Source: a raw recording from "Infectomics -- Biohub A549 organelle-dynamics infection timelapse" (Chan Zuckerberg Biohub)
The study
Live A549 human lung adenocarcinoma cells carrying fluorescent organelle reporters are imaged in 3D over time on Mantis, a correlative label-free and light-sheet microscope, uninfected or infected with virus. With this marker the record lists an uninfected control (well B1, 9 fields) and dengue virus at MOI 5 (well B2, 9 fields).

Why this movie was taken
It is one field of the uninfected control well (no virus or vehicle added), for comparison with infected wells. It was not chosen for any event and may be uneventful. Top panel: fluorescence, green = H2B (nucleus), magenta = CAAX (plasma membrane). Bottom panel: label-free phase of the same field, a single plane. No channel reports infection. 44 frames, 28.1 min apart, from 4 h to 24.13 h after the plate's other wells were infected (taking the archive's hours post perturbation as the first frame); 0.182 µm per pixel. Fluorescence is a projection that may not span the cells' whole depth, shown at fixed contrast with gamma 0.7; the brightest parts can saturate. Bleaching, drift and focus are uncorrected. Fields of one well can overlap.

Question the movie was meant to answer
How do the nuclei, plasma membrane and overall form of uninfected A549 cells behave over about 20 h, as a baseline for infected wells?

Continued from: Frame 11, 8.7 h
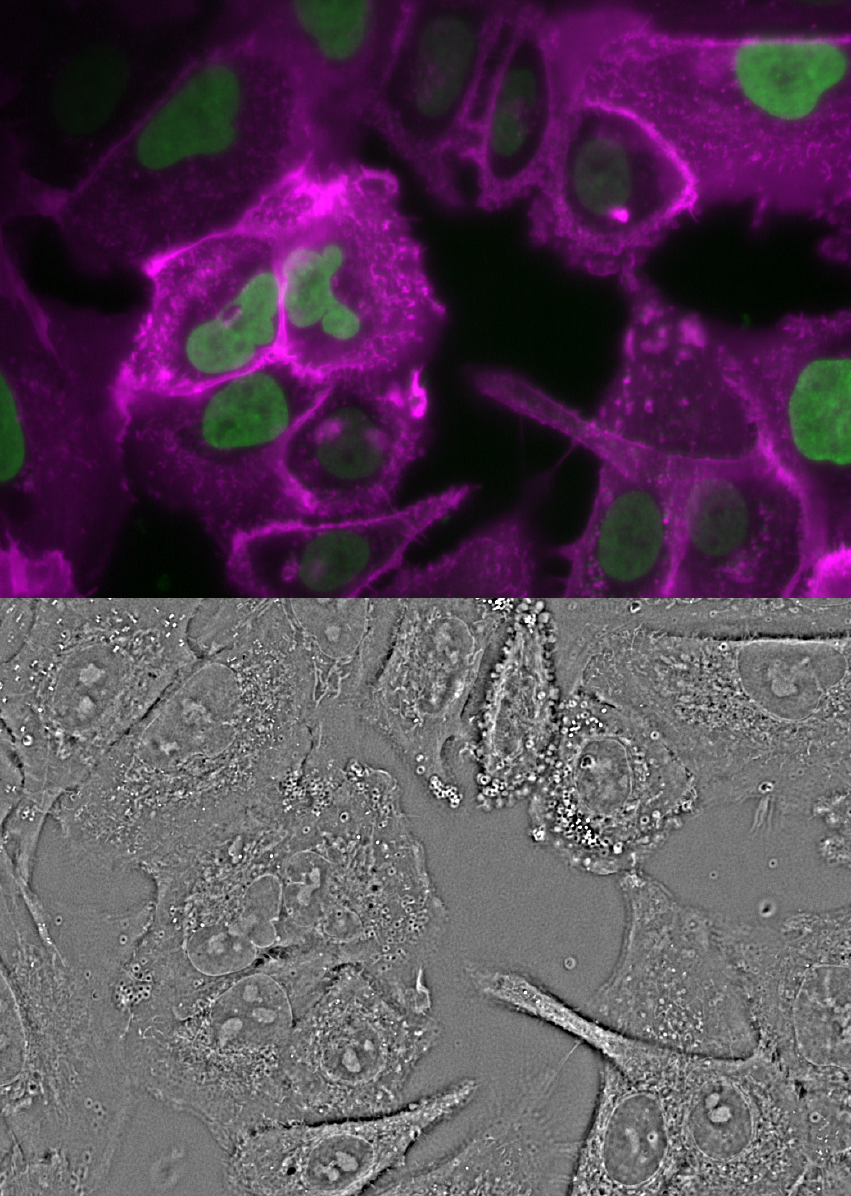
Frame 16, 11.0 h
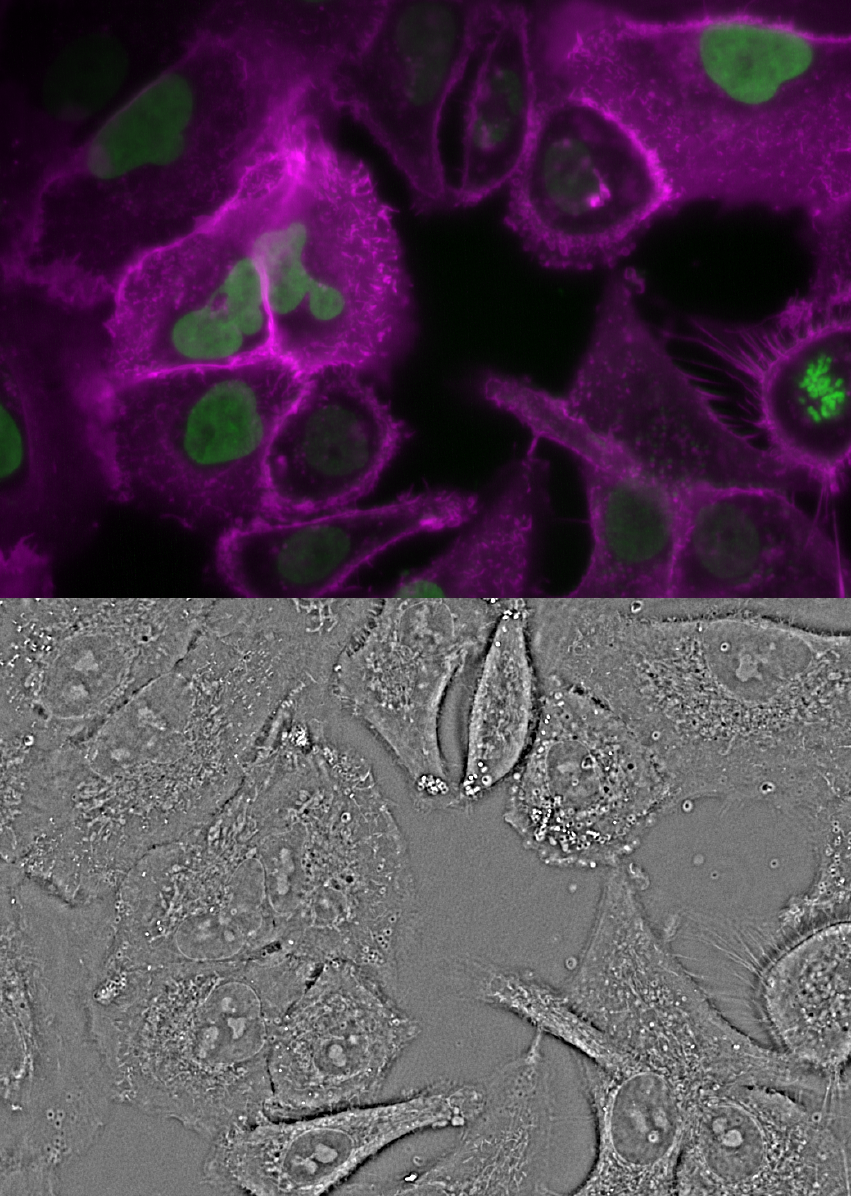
A second cell has entered mitosis: the bright-nucleus cell at the right edge. Its H2B turns grainy by 10.6 h, probably as chromatin condenses in prophase, and by 11.0 h it has resolved into separate clumps not yet aligned in a plate, consistent with prometaphase. The cell was still spread along the wedge until 10.6 h, so rounding took under 28 min. Its adhesions let go while CAAX-positive retraction fibres stay stretched across the vacated space. Phase no longer shows nucleoli or a nuclear border, as expected once the envelope breaks down.

The wedge stays spread beside the rounded cell, so it belongs to a neighbour. Its granular cytoplasm now runs without a border into the oval-nucleus cell below, beneath the tapered cell's arm, so that cell probably built it. Its folds and vesicles fade, and its tip narrows where it met the granule-rich cell, so that contact weakens.

At the lower edge, a bright nucleus comes into view by 11.0 h behind a lamella that never left, so this is probably the two-lobed cell moving back. At left, spreading margins fill the gap. A slit opens between the earlier daughters, whose right cell remains slender. No death is visible.

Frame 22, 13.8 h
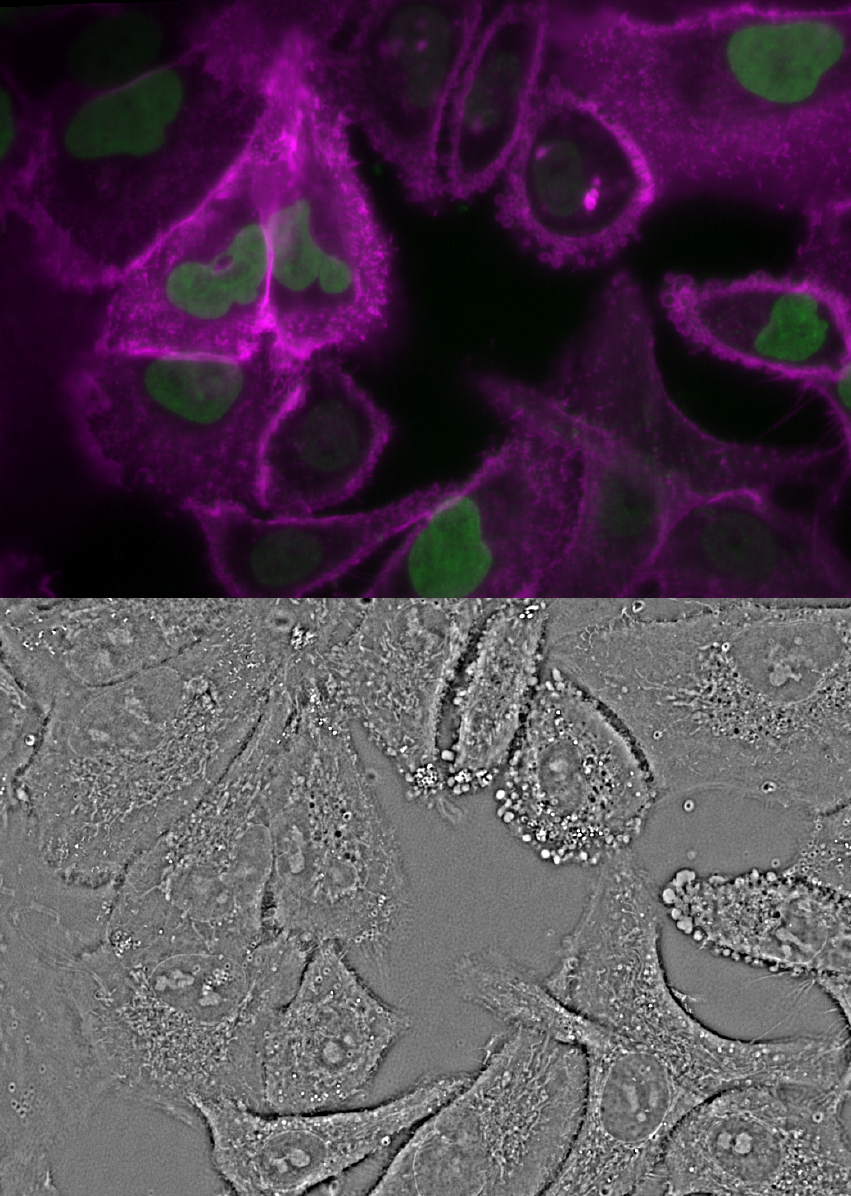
The right-edge cell completes mitosis. Its chromosome clumps gather more tightly by 11.5 h but are not clearly a plate; by 12.0 h two cells hold smooth, separate H2B nuclei, so anaphase and furrowing fell between frames. Both daughters received chromatin, though equal shares can't be judged and abscission is unresolved. The upper daughter pushes a CAAX-rich ruffle into the space once spanned by retraction fibres, then elongates there as its nucleus enlarges and becomes indented. The lower daughter largely leaves view.

By 13.4 h the upper daughter's tip and flanks carry rounded CAAX-lined protrusions, probably blebs, where cortical tension pushes membrane from weakly attached cortex. Similar bulges on the compact granule-rich cell and the slender earlier daughter accompany intact nuclei, arguing against apoptosis. Bright CAAX spots beside the granule-rich cell's nucleus persist, consistent with an endosomal compartment.

Below, the bright-nucleus cell at the lower edge advances and closes the gap beside the tapered cell. Its two-lobed nucleus and continuous lamella mark it as the group member whose body slid out of view by 7.3 h, so this is a return to old ground rather than a new arrival. The clustered cells draw into a shared upper point, probably under actomyosin tension. No death is visible.

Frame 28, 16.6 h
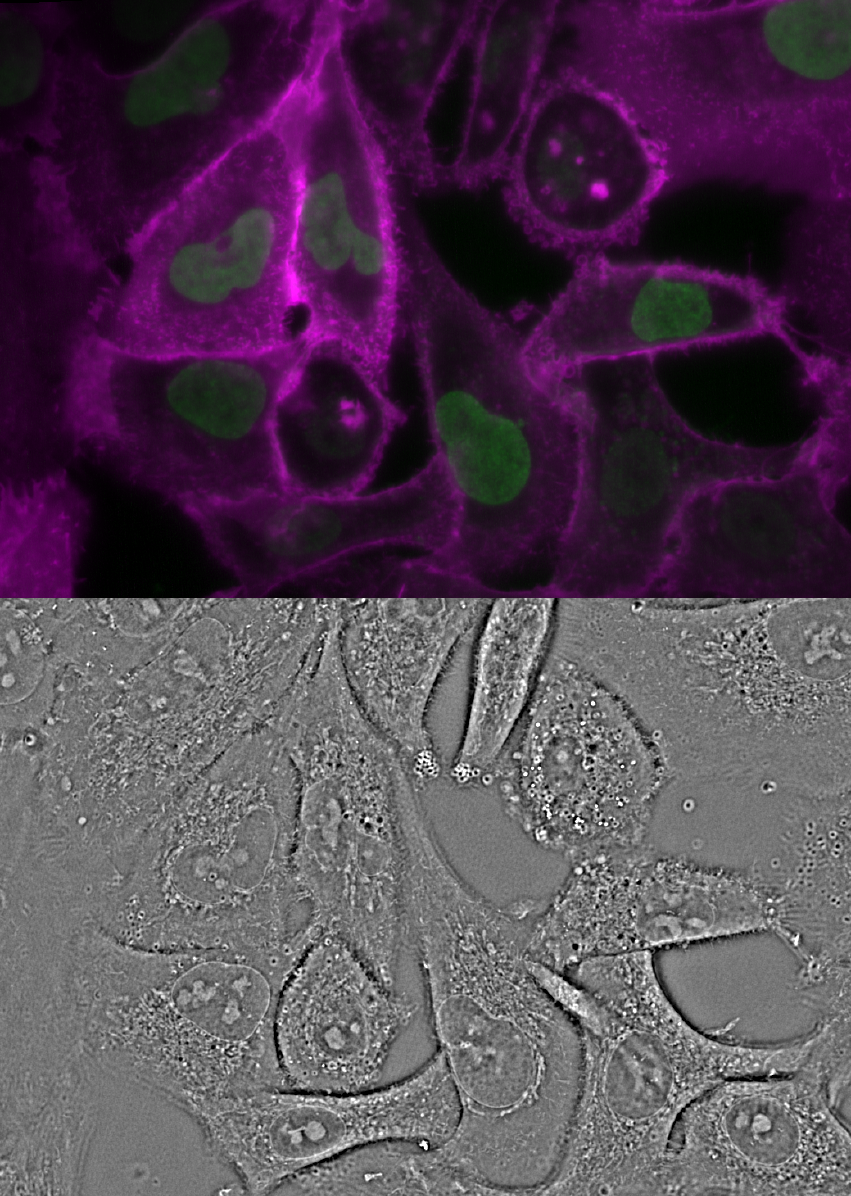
The two-lobed cell from the lower edge now migrates directionally, rather than just ruffling. A folded, CAAX-rich ruffle leads it into the central gap by 15.2 h. Its tip meets the right-hand cell of the cluster at 15.7 h, then extends along that cell's flank as a long process. The nucleus follows in a burst, shifting roughly 10 µm between 14.8 and 15.7 h and little afterwards, probably moved by actomyosin and its cytoskeletal links. It keeps the waist between its lobes and also carries a separate, tiny H2B-positive knob on the larger lobe, about 1–2 µm across and apparently attached by a thin neck, perhaps a local herniation or a micronucleus. The contacted cell has replaced its fringed lamella with a smooth, straight edge, consistent with contact inhibition of protrusion.

The upper daughter of the second division loses its blebs and spreads a flat lamella that reaches its neighbours by 16.6 h, further evidence against apoptosis. A small hole opens where the cluster meets the smaller cell below, probably as tension pulls their margins apart. That smaller cell again shows CAAX-rich perinuclear spots, probably endosomes, while its nucleoli stay intact. No division or death is visible.

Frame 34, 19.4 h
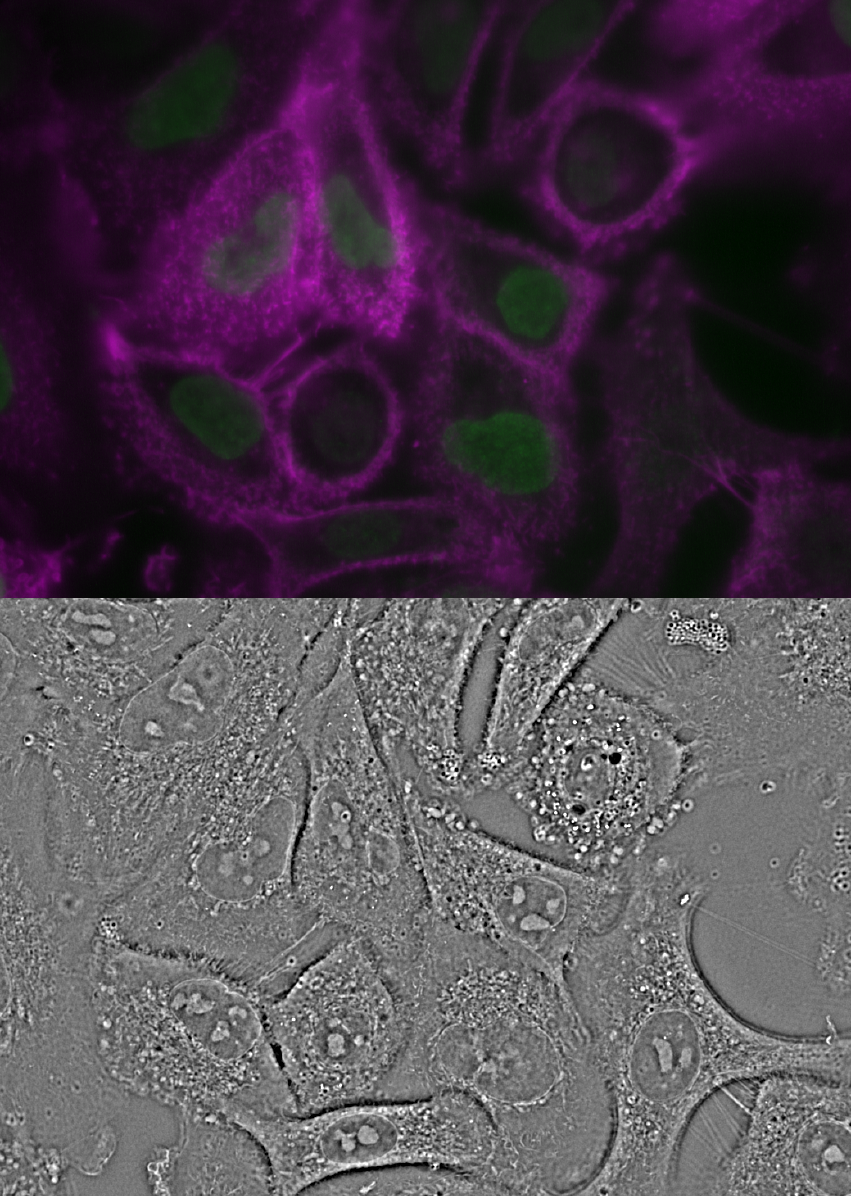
The upper daughter of the second division now crawls across the central space, with slow front advance followed by fast rear release. From 16.6 to 17.6 h its front spreads toward the cluster while its nucleus lags in the tapering rear. By 18.0 h the rear has pulled into a CAAX-lined loop, with a band of membrane crossing over the nucleus. H2B and the phase outline show one continuous oval nucleus beneath it, which by 18.5 h lies farther forward, so the nucleus is carried whole as actomyosin probably contracts the rear. CAAX-rich tufts and retraction fibres mark the released adhesions, and the cell ends compact and triangular beside the cluster.

The tapered cell also lets go: its long arm, out since 7.7 h, is withdrawn between 18.0 and 18.5 h, leaving retraction fibres over its neighbour. The daughter now occupies the place of the migrating cell's long process, and that cell's nucleus has turned but stopped advancing. Its lobe persists, while the tiny H2B knob is no longer resolved after 17.6 h, so whether it is a herniation or a micronucleus stays open.

The hole below the cluster opens into a strand-spanned gap as the left neighbour pulls back. The granule-rich cell extends a spiky margin and its phase-dark inclusions enlarge. Its lost perinuclear CAAX spots may reflect defocus. No division or death is visible.

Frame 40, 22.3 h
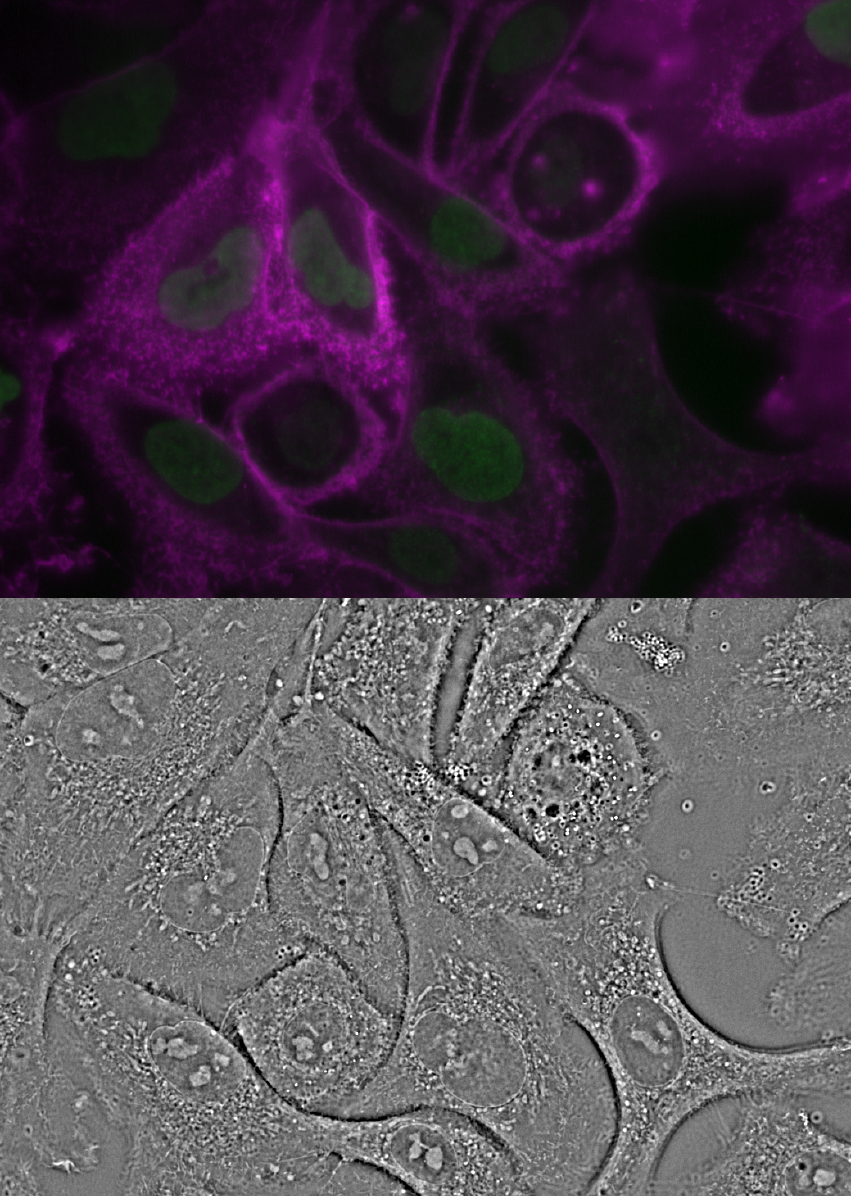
The cells are closing the gaps between them, and the sheet becomes more continuous at its centre. Below the cluster, the strand-spanned gap shrinks through 21.3 h to tiny openings by 22.3 h as neighbouring margins spread and meet, probably sealed by lamellipodia and new cell–cell adhesions. The upper daughter of the second division changes from a compact triangle to a spindle from 20.9 h. Its tip extends toward the cluster's apex, its nucleus follows, and its body fills the space beside the granule-rich cell.

At the left edge, a cell instead pulls away by 21.3 h, leaving CAAX-positive strands. On the right, a flat margin advances into bare substrate.

The granule-rich cell's perinuclear CAAX spots return by 19.9 h, supporting defocus rather than loss. A CAAX ring encloses one of its growing phase-dark inclusions at 21.3 h, about 2 µm across, so that one is probably a membrane-bound vacuole of endocytic origin. The migrating cell's nucleus keeps its lobe as a shoulder, and a small H2B spike on the larger lobe from 19.9 to 20.9 h is probably the earlier knob, still attached, which favours a herniation over a free micronucleus. The cluster's indented nuclei keep their shapes. No division or death is visible.

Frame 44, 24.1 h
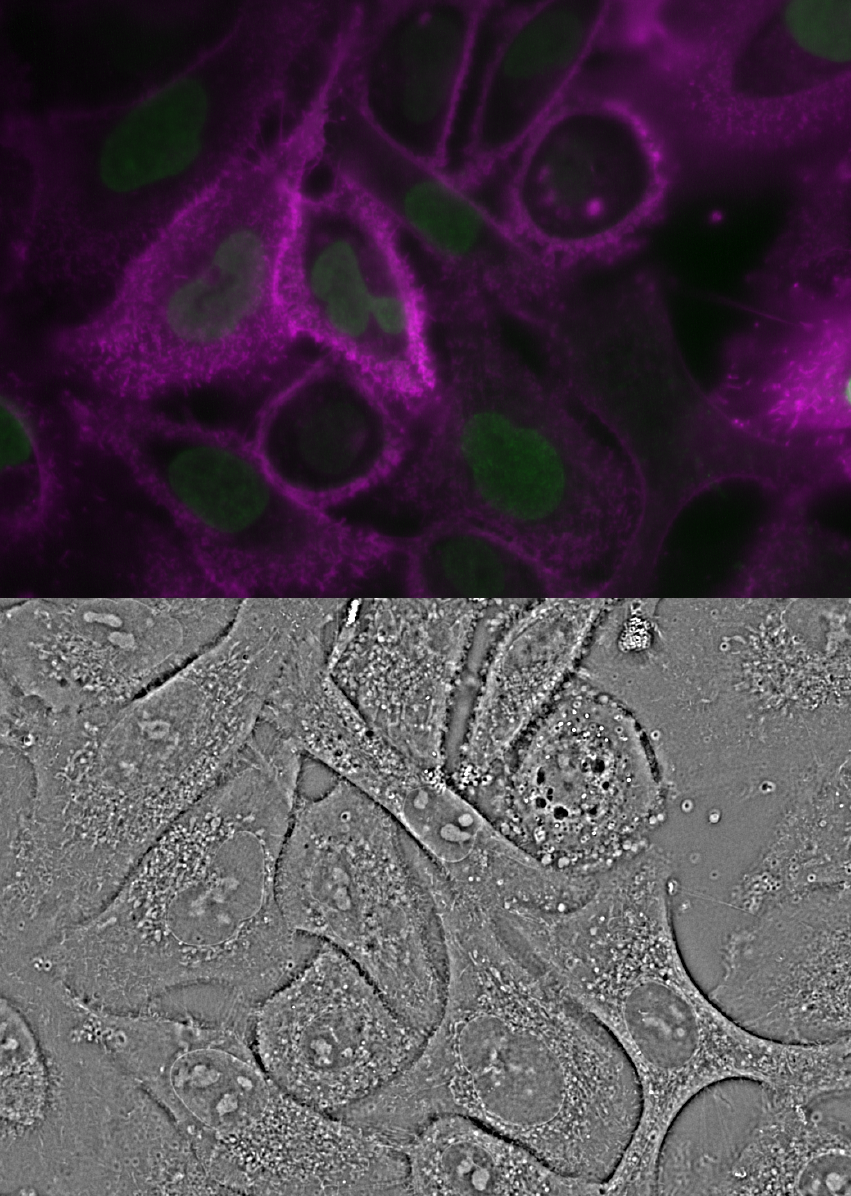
The migrating cell is filling more of the central space. Its broad lamella advances until the gap to the three-armed neighbour, the oval-nucleus cell that made the wedge, is a narrow slit, and its nucleus moves the same way, probably carried by actomyosin flow. The nuclear lobe remains as a shoulder. The second division's upper daughter keeps elongating and moving toward the cluster's apex, where a small opening appears by 23.2 h. Below the cluster, the nearly closed gap reopens from 22.7 h and is a clear lens, crossed by strands, by 24.1 h. Closure here is therefore reversible, probably because tension in the sheet outpulls young contacts.

At the right edge, a cell spreads into bare substrate with CAAX-rich ruffles, and H2B at the boundary by 24.1 h suggests its nucleus follows. The cluster's right nucleus has a sharper bud, still joined by a thin bridge. The bright H2B-channel rod at 23.2 h lies in cell-free space, is a coarse granular mass in phase and vanishes by 23.7 h, so it is probably debris, not a metaphase plate.

This baseline ends with two observed divisions, reversible ruffling and blebbing, irregular but mostly stable nuclei, and no confirmed death; the granule-rich cell remains vesicle-laden and attached.

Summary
These A549 cells form a loose sheet in which actin-driven protrusion, adhesion and probably actomyosin contraction continually reshape edges and contacts. H2B reports chromatin; CAAX reports the cell surface and some internal membrane. From 4.0 to 8.7 h, margins ruffled, withdrew and respread, often within one 28 min interval. One cell rounded on retraction fibres at 5.4 h, was furrowed at 5.9 h and had two interphase-like nuclei by 6.3 h. A second showed clumped chromosomes at 11.0 h and was two cells by 12.0 h; its upper daughter blebbed briefly, spread, then crawled, carrying its nucleus forward intact as the rear released near 18.0 h. A cell with a two-lobed nucleus withdrew over the lower edge by 7.3 h, came back from 11.0 h and migrated into the central gap. Neighbours closed much of the open space by 22.3 h, although one gap below the cluster reopened by 24.1 h. Lobed nuclei deformed but stayed largely intact, and no death was confirmed.

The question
The movie answers it partly. Without virus, most nuclei remain intact interphase bodies with visible nucleoli; irregular nuclei are already present at 4.0 h and persist at 24.1 h. Membranes ruffle, bleb and carry vesicle-like spots, while cells round for mitosis (5.4 h), respread (8.7 h) and migrate to fill gaps (16.6–24.1 h). Rounding, blebs, lobed nuclei or CAAX spots alone therefore cannot indicate infection. One field with two divisions cannot give reliable division or death rates, and cells leave view. Both reporters dim, H2B smoothly from start to end as bleaching would, with focus adding to it, so intensity is a poor baseline. No infected well is shown for comparison.

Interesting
1. The cluster's lobed nuclei keep their deep indentations for 20 h while their cells change from broad to tapered. This could reflect aneuploidy, altered lamina or cytoskeletal constraint. Persistence is clear, the cause unknown. Lamin A/C and B1 staining, DNA content measurement and brief actomyosin or microtubule inhibition could separate these.

2. The compact granule-rich cell stays attached, with recurring CAAX spots and, from about 18 h, enlarging dark inclusions in phase. A CAAX ring surrounds at least one (21.3 h), which favours membrane-bound vacuoles such as swollen endosomes, macropinosomes or lysosomes; others may be lipid droplets or lamellar bodies. In other cells, disturbed macropinosome traffic enlarges vacuoles [PMC4329815]. I am confident they accumulate, not of their identity. A fluid-phase dextran, LAMP1 and lipid labelling, ABCA3 staining and a viability dye would test this.

3. The first division's daughters respread unequally: the right one remained slender and thick-edged from 6.3 to at least 16.6 h. Unequal inheritance of adhesions or volume, or crowding by neighbours, could explain it. The difference is clear, but this is one pair. Tracking many pairs with 3D volume and paxillin, in sparse and crowded fields, would test it.

